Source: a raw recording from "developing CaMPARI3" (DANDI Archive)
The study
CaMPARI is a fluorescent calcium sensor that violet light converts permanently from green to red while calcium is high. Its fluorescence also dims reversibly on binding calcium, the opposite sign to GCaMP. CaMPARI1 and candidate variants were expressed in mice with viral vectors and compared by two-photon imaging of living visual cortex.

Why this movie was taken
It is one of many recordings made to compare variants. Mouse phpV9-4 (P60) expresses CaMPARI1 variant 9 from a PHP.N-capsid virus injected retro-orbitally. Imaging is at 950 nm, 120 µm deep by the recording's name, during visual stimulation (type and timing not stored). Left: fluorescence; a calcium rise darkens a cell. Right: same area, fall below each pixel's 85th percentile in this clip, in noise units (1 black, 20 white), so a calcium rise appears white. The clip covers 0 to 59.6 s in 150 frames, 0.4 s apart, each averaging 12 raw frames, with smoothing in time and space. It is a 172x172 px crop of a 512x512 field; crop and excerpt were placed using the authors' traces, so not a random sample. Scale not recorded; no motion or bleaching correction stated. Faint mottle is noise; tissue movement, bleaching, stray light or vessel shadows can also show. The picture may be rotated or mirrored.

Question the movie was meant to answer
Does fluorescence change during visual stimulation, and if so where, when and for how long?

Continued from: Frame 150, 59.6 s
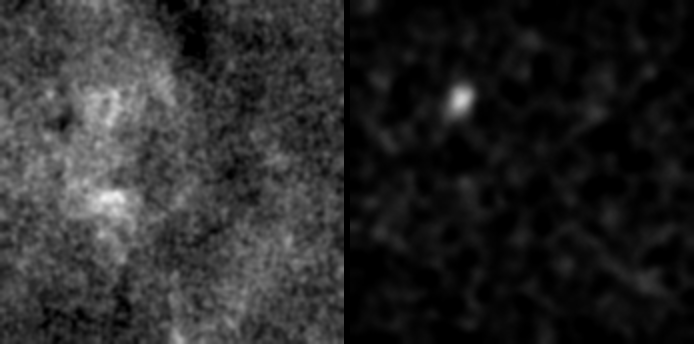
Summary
In visual cortex, spiking lets calcium into neurons, and pumps and exchangers then remove it. CaMPARI1 variant 9 dims while calcium is bound and brightens on release. Two bright cell bodies, probably neurons, lie in labelled neuropil here, and only the one nearer the large vessel gap changed strongly. Figures below are the share of its excess brightness over nearby neuropil that it lost.

- 0 to 5.6 s: this cell was bright, presumably at low calcium, with a small step down of about 15% from 3.2 to 4.0 s.
- 5.6 to 28.8 s: it dimmed to about half by 10.0 s and to just over 70% around 16.4–17.2 s, its centre at the 20-unit display ceiling from 12.8 to 19.2 s. It then recovered with pauses, to about 15% at 28.8 s, as expected if sustained calcium entry gave way to clearance.
- 28.8 to 38 s: the last 15% returned slowly.
- 38 to 52 s: it stayed at full brightness.
- 52 to 59.6 s: it dimmed again and faster, to about 55% at 57.2–57.6 s (peak just under 19 units at 55.6 s), and was still about 44% down when the clip ended.

Two reversible dimmings in one cell, while its neighbour kept its brightness and the tissue kept its position, strongly favour repeated calcium rises over bleaching or sideways movement; a small local focal effect is not excluded.

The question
The movie answers this partly. Fluorescence did change, in one cell body near the large vessel gap, strongest on its vessel-facing side. It fell for about 23 s (onset about 5.6 s, deepest near 16.8 s, mostly recovered at 28.8 s, fully by about 38 s) and again from about 52 s for over 7 s, without recovering by 59.6 s. The second cell had only edge patches of 6 to 9 units late in the clip, little above mottle of 5 to 8, on a slow loss of about 15% of its excess brightness over the minute. The neuropil had no local response; the whole field lost about 5% of its light, probably mild bleaching or slow drift. The movie cannot show that the stimulus caused either event, because its timing is missing, and the placed crop says nothing about how common such cells are.

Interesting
1. The first dimming lasted about 23 s plus a 9 s tail. Purified CaMPARI1 releases calcium with a half-time of about 2.4 s (PMC6202339), too fast alone to explain a deficit that took about 6.5 s to halve, unless variant 9 is slower. Prolonged firing could explain it, or an astrocyte, whose calcium spikes last about 25 s in anaesthetised rat cortex (PMC387267). I am fairly sure of the duration but not the cause. Cell-attached recording and a cell-type marker would test this, with stopped-flow kinetics on purified variant 9.

2. The second dimming went from one-eighth to nearly half lost in roughly 2 s, against about 4 s for the first, yet stopped shallower. Denser but shorter firing could do this, which would mean sensor binding alone did not set the first pace, and that the second plateau was not sensor saturation. With two events and temporal smoothing, my confidence is moderate. Repeated stimuli of graded strength with faster, unsmoothed imaging would test it.

3. The second bright cell never responded clearly. It might prefer another stimulus, be silent, or carry so much sensor that calcium is buffered; its slow late decline could be bleaching or a weak response. I am confident there was no large response, but not why. Varied stimuli, electrical recording and comparison of response with expression level would separate these.

